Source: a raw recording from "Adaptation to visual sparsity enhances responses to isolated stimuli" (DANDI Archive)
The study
The authors image genetically targeted neurons of the motion-vision pathways in the optic lobe of living, head-fixed Drosophila by two-photon microscopy while the fly views light and dark patterns. They ask how these neurons adapt to stimulus sparsity, that is, whether contrast changes are rare and isolated or dense.

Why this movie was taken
It is one of many recordings of several cell types, made to compare responses across stimuli; it was not chosen for what it shows and may be uneventful. Mi1 neurons (ON-pathway medulla cells) express GCaMP6f (brighter = more calcium; listed as UASGC6f; R19F01) in a female aged 2-7 days. Top: fluorescence. Bottom: change from each pixel's median in this clip (grey none, white brighter, black dimmer). One optical plane, first minute of 13 min, 195 frames, each averaging 4 raw frames, about 0.31 s apart at the stated 13 frames/s (the file also carries a conflicting rate of 3). Stimuli and their times are not recorded; scale unknown; orientation may be rotated or mirrored. Background was subtracted and the images smoothed. Alignment jumps were undone in 50 raw frames; remaining whole-image jumps are not neural activity. Speckle is photon noise, paired black and white edges may be tissue motion, and faint stripes are stray stimulus light.

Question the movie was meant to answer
Does calcium in Mi1 neurons change during visual stimulation, and if so where, when and in which direction?

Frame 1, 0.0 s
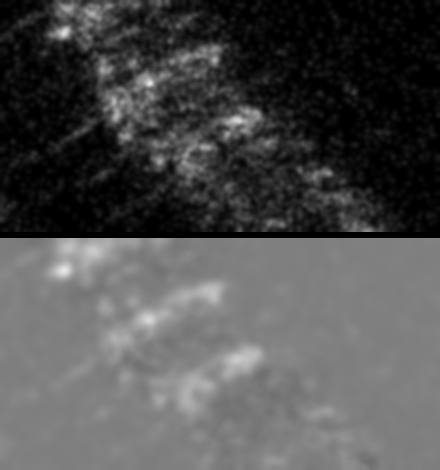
Mi1 neurons repeat once per medulla column, so their arbors form a map of visual space. In the fly, photoreceptors inhibit L1, and L1's glutamate in turn inhibits Mi1. A brightening therefore releases Mi1 from inhibition and depolarizes it, calcium enters, and Mi1 excites T4 motion detectors through acetylcholine. Each Mi1 cell arborizes mainly in layers M1, M5 and M9–10. GCaMP6f reports this calcium with some lag, and the experiment asks how the response depends on whether contrast changes are rare or dense.

Here the Mi1 arbors form an oblique strip of neuropil crossed by parallel columns. Thin neurites leave one side in line with the columns; they are probably cell-body fibres heading to the medulla cortex, which would make that edge the distal one (M1) and the opposite edge M9–10.

Calcium is already uneven. Two separated columns, plus a patch at the strip's upper end, are above their clip medians along much of their length, while the tissue between and below them is near or slightly under its median. Whole columns standing out from their neighbours suggests local, column-by-column activation, perhaps by a bright feature in those cells' receptive fields. One frame cannot show whether this calcium is rising or falling, and the stimulus is unknown.

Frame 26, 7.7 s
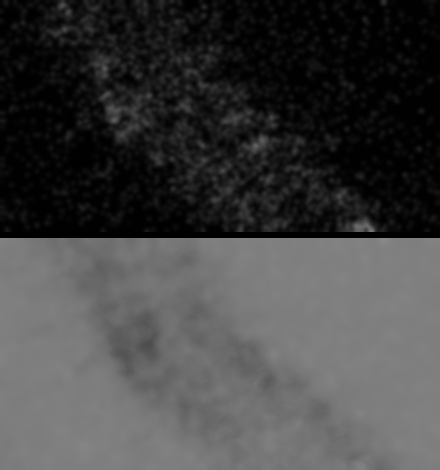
The two active columns lose their extra calcium within about 1.2 s, so the first frame caught a transient, not a standing difference between cells. Between about 1.2 and 3.7 s the gain lies further down the strip, mainly in spots along the presumed proximal edge (M9–10, where Mi1 contacts T4), with fainter column-like streaks, while upper columns slip below their medians. Activity thus shifts to different columns, as expected if light increments reach different parts of visual space.

Mi1 neurons then respond together across the whole map to two flashes. Stray stimulus light fills the background from about 4.0 to 5.2 s and from 6.2 to 7.4 s. Each time all columns brighten from distal to proximal edge, peak within about 0.3 s of full light (4.3 and 6.5 s), and already decline while the light is still on. After light-off they keep falling, to about a sixth of the first peak by 5.8 s, and they are low again at 7.7 s.

This is calcium and not the stray light itself, which is flat during each flash and only about a tenth as large. It is the ON response expected when light lifts L1's inhibition, and darkness restores it. In other recordings Mi1 calcium also rises transiently at light onset and relaxes while the light stays on (PMC6845231).

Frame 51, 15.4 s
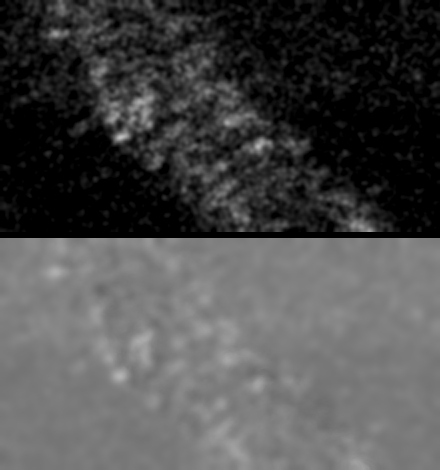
Mi1 neurons answer a regular train of flashes, all columns together. Stray light marks four more light periods, starting near 8.3, 10.4, 12.4 and 14.4 s, each about 1 s long and repeating about every 2 s. Calcium peaks at about 8.6, 10.8, 12.6 and 14.8 s, roughly four times its value in the intervening dark, when the arbors sink to lows near 8.0, 10.2, 12.2 and 14.2 s. At 15.4 s the light is just going off and calcium is already on its way down.

Each response climbs for about 0.3–0.6 s and then loses about a fifth of its height before the light ends, as expected of a transient ON signal: L1 is silenced at light onset, Mi1 depolarizes, and later inputs or adaptation pull it back. L1's renewed glutamate release can explain the faster fall in the dark, which GCaMP6f follows within a second. The peaks stay nearly the same from flash to flash, so these cells show no obvious fatigue over this train.

Distal, middle and proximal arbors rise together, and the presumed cell-body fibres brighten too, while the tissue hardly moves. This favours a calcium rise throughout each Mi1 cell over refocusing. A flash reaches all columns at once, which is why no column stands apart here.

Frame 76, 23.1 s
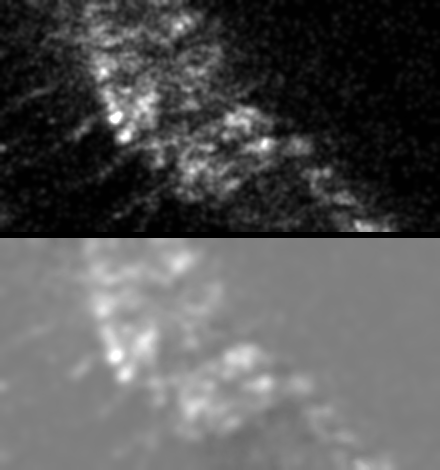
Mi1 neurons give one last shared flash response and then switch on in sequence along the retinotopic map. Stray light marks the flash from about 16.3 to 17.4 s, and calcium peaks at 16.6–16.9 s. In the dark afterwards the arbors fall to about a quarter of their medians by 18.5 s and stay there until about 19.4 s, longer than between flashes, as expected if L1's inhibition now persists.

Calcium then returns without any strong stray light. Two proximal spots in the lower columns rise first, from about 19.1 s, while everything around them is still dark. Columns at the strip's upper end follow (20.3–20.6 s), next the middle columns (21.5–22.2 s), and by 23.1 s the front has reached columns further down, with tissue beyond it still slightly low. The gain fills both edge bands, with streaks linking them, and presumed cell-body fibres brighten too.

A slowly moving or successive light increment, releasing L1's inhibition column by column, is a likely cause. The tissue is displaced between about 19.5 and 22.5 s, so single spots could partly be arbors entering the plane, but the order persists when the displacement is allowed for. The early proximal pair also shows that the sequence is not strict.

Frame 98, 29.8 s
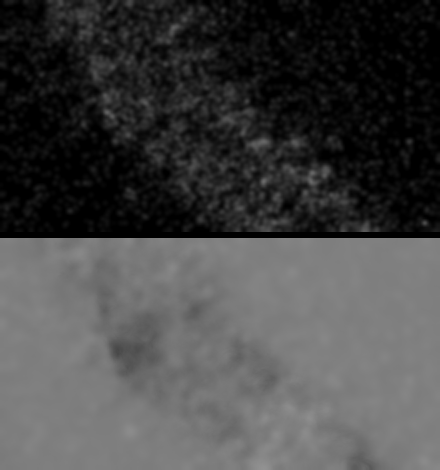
Mi1 neurons hold raised calcium over most of the map and then pass a fast wave along it, from the upper to the lower columns. From 24 to 26 s activity is broad and sustained, strongest in middle to lower columns at over twice their medians, and proximal spots further down peak near 25.5 s. It sags to a dip at 27.4 s, when only the lowest proximal spot remains very bright.

The wave starts in the upper columns at 28.0 s, crosses the middle ones at 28.3 s, fills the lower ones from edge to edge at 28.6 s and is left only in the lowest at 28.9–29.2 s. It thus crosses the visible map in about 0.8 s, with each column up for well under a second, and its peaks are about twice those evoked by the flashes. A bright edge or bar moving across visual space, lifting L1's inhibition in one column after the next, explains this best. The tissue does not shift sideways and the columns stay resolved, so a rocking focal plane is a poor explanation. The presumed cell-body fibres flare at 28.0 s with the first part of the wave and fade behind it, which fits calcium rising through whole Mi1 cells.

By 29.8 s the gain has collapsed, upper and middle columns lowest. GCaMP6f can decay this fast once the local light increment has passed.

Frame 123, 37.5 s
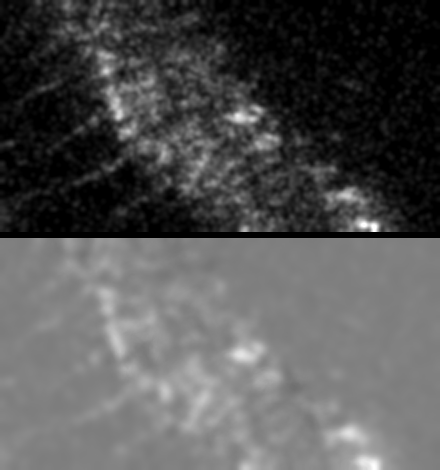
Mi1 columns regain calcium slowly, upper ones before middle ones, while the lower ones lag. All arbors are low from about 30.2 to 31.1 s, as they were in darkness. Signal then returns mainly in upper and middle columns, although paired light and dark edges at 32.3 s show that tissue also shifted. By 33.8 s the upper distal band dominates. At 35.1 s upper and middle columns are bright in both edge bands while those further down stay below their medians. The gain fades at 36.3 s, and at 37.5 s proximal spots in the lower columns light up as upper and middle arbors rise again.

This progression takes several seconds, far slower than the wave at 28.0–28.9 s, so it needs a different stimulus, perhaps one that changes or moves slowly, or a more gradual release from L1's inhibition. Whole columns differ sharply from their neighbours when the tissue is back in register at 35.1 s, so local calcium is the better reading there.

The distal lead at 33.8 s is too long for conduction within a cell, so uneven focus or mixed columns probably contribute. The cell-body fibres reappear with the arbors, which fits either cell-wide calcium or returning focus.

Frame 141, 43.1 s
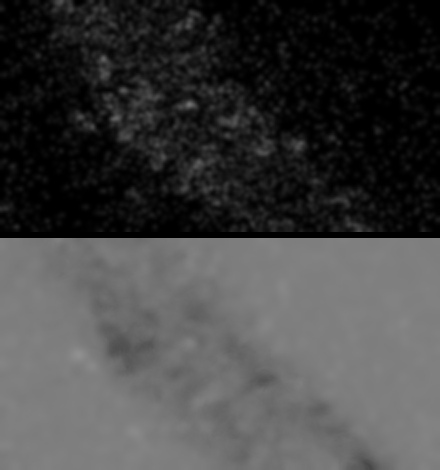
Mi1 neurons carry a second fast wave, now in the opposite direction, from the lower columns to the upper ones. Activity builds everywhere from 37.5 s; the lower columns peak first, at 38.5 s and about 3.5 times their median, the middle ones follow at 38.8–39.1 s and the upper ones at 39.4 s, by which time the lower ones have nearly returned to median. The wave crosses the visible map in about 0.8 s, as fast as the one at 28 s, and fills columns from distal to proximal edge while the background stays nearly dark. A bright edge or bar moving the other way, lifting L1's inhibition column by column, fits best: tissue shifts sideways hardly at all while the wave passes, and the same columns are sharp at its start and middle.

From 39.7 to 40.6 s the tissue is displaced and smeared, so the image then says little about calcium. Lower proximal spots flare again at 40.9–41.2 s, with a weaker rise across the rest of the map; this could be another brief light increment or tissue returning to the plane.

Nearly all arbors are under their medians by 42.2 s and stay so at 43.1 s, near the level they reached in darkness between flashes. Restored L1 inhibition is therefore enough to explain this low without invoking lost focus.

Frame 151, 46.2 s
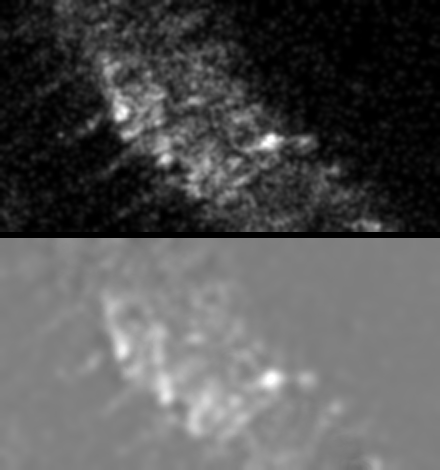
Mi1 neurons leave their low gradually and start to activate from the middle of the map. Calcium stays low until about 44.3 s. At 44.6–45.2 s the arbors return toward their medians, but paired light and dark edges show that tissue moved, so that step is not clearly calcium. By 45.5 s, with the tissue back in place, a compact distal patch in the middle columns brightens with an adjoining cell-body fibre, while columns just below stay under their medians; one proximal spot far down the strip is already bright. At 46.2 s the gain fills the middle columns at both edges, reaching nearly twice the median, while the upper and lowest columns rise less and the background stays dark.

A local light increment that lifts L1's inhibition in these columns first would fit, letting calcium enter within a second and then spread to neighbours as more columns are lit. A uniform focus change would not explain the local start. Refocusing could still contribute, since arbors and fibres also look sharper at 46.2 s, but the fibres brightened with the arbors during flashes in still tissue too, so their return is compatible with calcium. The isolated lower spot shows that the rise is not a strict sweep.

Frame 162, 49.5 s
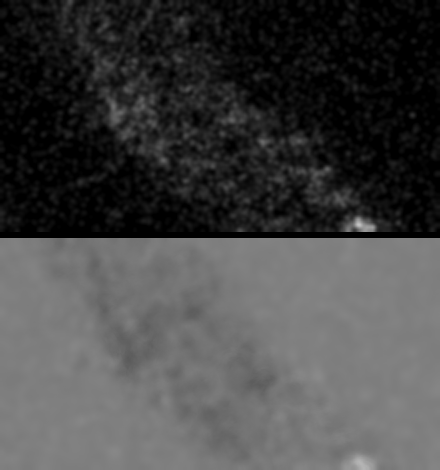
Mi1 neurons pass a third fast wave along the map, again from the lower columns to the upper ones, and then nearly all lose their calcium. The lower columns surge from edge to edge at 46.8 s, to three times their median, while the upper ones drop to or below theirs; the wave is in lower and middle columns at 47.1–47.4 s and reaches the upper ones at 47.7–48.0 s. It crosses in about 1.1 s. The cell-body fibres brighten in the same order, those of lower columns by 47.1 s and those of the uppermost at 47.7 s, while the tissue stays in place until a brief jump at 48.0 s. Calcium therefore probably rises through each Mi1 cell as a bright edge or bar moves over its receptive field and lifts L1's inhibition. The same cells carried the 28 s wave in the opposite direction, so Mi1 follows motion either way, as expected of a cell that feeds T4 without being direction-selective itself.

Afterwards the arbors fall to near their medians at 48.3–48.6 s and to about half by 49.5 s. The faint stray light seems still raised then, so the decline may be the end of a transient response more than a return to darkness. The lowest proximal spot fades more slowly than the rest and still stands out at 49.5 s; it could be a Mi1 terminal that clears calcium late, or an arbor in better focus.

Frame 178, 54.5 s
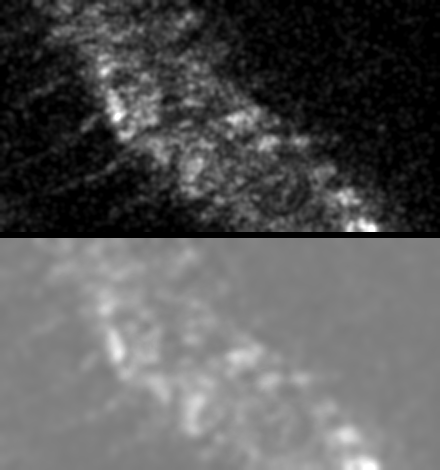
Mi1 neurons lose still more calcium, then regain it across the whole map at once. The arbors sink to about a third of their medians at 51.1 s, when even the dense distal and proximal bands nearly vanish; this is close to their level in darkness after the flashes, so restored L1 inhibition is enough to explain it. Signal partly returns by 52.0–52.3 s and then stalls, but light and dark edges along the distal band through 52.9 s show tissue motion. By 53.5 s upper, middle and lower columns all exceed their medians by about a half. At 54.5 s the gain persists, strongest at both edges and in the lowest proximal spots.

A widespread light increment lifting L1's inhibition could drive this shared rise. The faint stray light rises at about the same time, near 53.2 s, which supports a brighter screen, although it is far weaker than during the flashes. Some cell-body fibres are already visible at 52.0–52.9 s while the neuropil is dim, so refocusing alone explains the later jump less well.

Unlike the fast waves, this rise has no order along the map, and unlike the flash responses it lasts for more than a second without falling. The stimulus has therefore probably changed to one that keeps exciting many columns.

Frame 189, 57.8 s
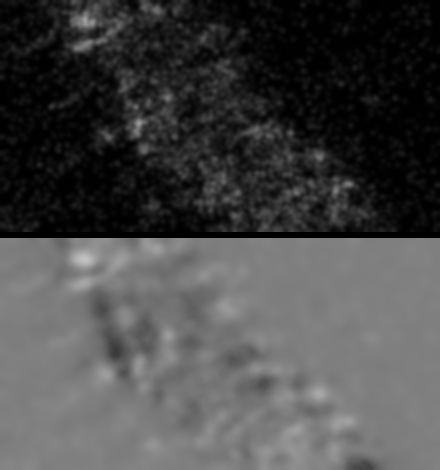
Mi1 columns carry a fourth fast wave, from upper through middle to lower columns, before most of their calcium is lost. The shared rise fades unevenly through 55.7 s, as paired light and dark edges show tissue moving. At 56.0 s upper columns lead, along with some middle proximal spots. At 56.3 s the wave fills upper and middle columns with a clear edge, and columns beyond it are still near their medians. By 56.6 s the middle to lower columns are very bright from edge to edge, three times their median, with adjoining cell-body fibres; at 56.9–57.2 s the gain lies in the lower columns while upper ones fall below their medians.

The crossing takes about 1 s, close to the earlier waves in either direction, and its peaks are again about twice those of the flashes. A bright edge or bar crossing visual space, relieving L1's inhibition column by column, fits best. Tissue is displaced at 56.0 s, which blurs the start, but the order holds when that is allowed for, and the fibres peak in turn with their columns. The stronger response to a local moving increment than to a flash of everything could reflect surround inhibition or a difference in contrast; the movie cannot separate these.

At 57.8 s arbors are dim almost everywhere, but the strip has visibly shifted, so the last part of the fall is not clearly calcium decay.

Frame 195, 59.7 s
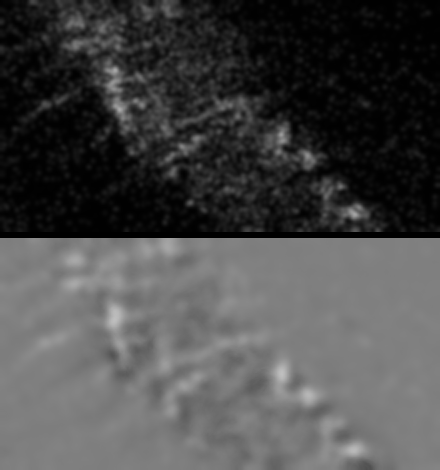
Mi1 neurons reach another low across the whole map and then regain signal in selected columns. By 58.8 s the arbors have fallen to about a third of their medians, near the level they reach in darkness, so restored L1 inhibition could account for most of it; they also blur until columns and cell-body fibres can hardly be told apart, so tissue leaving focus may add to the fall. At 59.1 s the distal band and a fibre are recognizable again while the neuropil is still dim. By 59.4 s two neighbouring middle columns stand out as streaks, with the distal band and several proximal spots. At 59.7 s the streaks have softened slightly as lower proximal spots brighten, while tissue between stays near or below its median and the background dark.

The streaks are bright against their own neighbours, so they could be single Mi1 columns released from L1's inhibition. But the tissue lies displaced from its usual place throughout 57.8–59.7 s, by roughly a third to a half of the spacing between proximal spots, and dark edges flank the bright spots. Part of the gain and loss against each place's median is therefore displacement, and the plane may cut different arbors than before. Unlike the wave at 56.0–57.2 s, this episode is weak evidence for local calcium.

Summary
Mi1 neurons repeat once per medulla column, so their arbors map visual space. From other work, light increments relieve L1's glutamatergic inhibition; Mi1 depolarizes, calcium enters, and Mi1 excites T4.

At 0.0 s two separate columns carry extra calcium, which they lose by about 1.2 s. From 4.0 to 17.4 s seven flashes, betrayed by stray stimulus light, come about every 2 s. All columns answer each one: calcium peaks within about 0.3–0.6 s at roughly four times its level in the dark, sags while the light is on, and falls after light-off. Later the light is not so plain. Calcium returns slowly, upper columns first, from 20.3 to 25 s. Four fast waves then cross the map, each in about 0.8–1.1 s: upper to lower at 28.0–28.9 s, lower to upper at 38.5–39.4 s and 46.8–48.0 s, upper to lower at 56.0–57.2 s. Between these, broad or partial rises alternate with lows near the dark level. Tissue motion spoils some intervals, notably 19.5–22.5, 32–33, 39.7–40.6, 44.6–45.2 and 57.8–59.7 s.

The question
Yes. Mi1 calcium rises at light onset and falls in the dark, across the whole map, in all seven flashes. The tissue is nearly still then, distal and proximal arbors respond together, and the calcium trace departs from the flat course of the stray light, so neither motion nor the light itself explains it. The direction is that of an ON cell, and the decline during the light matches known Mi1 responses (PMC6845231). Calcium also changes column by column, best seen in the four fast waves, which run in both directions. A moving bright edge or bar is the likely cause, but no stimulus record or strong stray light confirms it. Slow rises (20–25 s, 32–36 s), shared rises (53–55 s) and single columns (0.0 s) are probably calcium too, with unknown stimuli. Whether responses depend on sparsity cannot be told from this minute.

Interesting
1. The fast waves peak about twice as high as the flash responses in the same columns. Mi1 may be restrained when its neighbours are lit as well, through surround inhibition, or adapted by the dense flash train; contrast could also simply differ. The difference is certain, its cause is not. Flashing small and large patches of equal contrast at dense and sparse rates would separate these.

2. Presumed cell-body fibres brighten with each flash in still tissue and, in the wave at 46.8–48.0 s, in turn with their columns. Depolarization therefore probably raises calcium throughout the Mi1 cell and not only at its synapses. Confidence is moderate, since scattered light from bright neuropil could add to the fibres. Imaging somata and fibres alone during flashes, with a calcium-insensitive red marker, would decide.

3. Two lower proximal spots brighten from 19.1 to 20.3 s while the columns around them stay dark. Mi1 terminals in presumed M9–10 may gain calcium independently of M1 and M5, perhaps through local presynaptic input. Confidence is low: tissue was shifting, and an arbor cut obliquely by the plane would look the same. Volumetric imaging of single labelled Mi1 cells would test it.

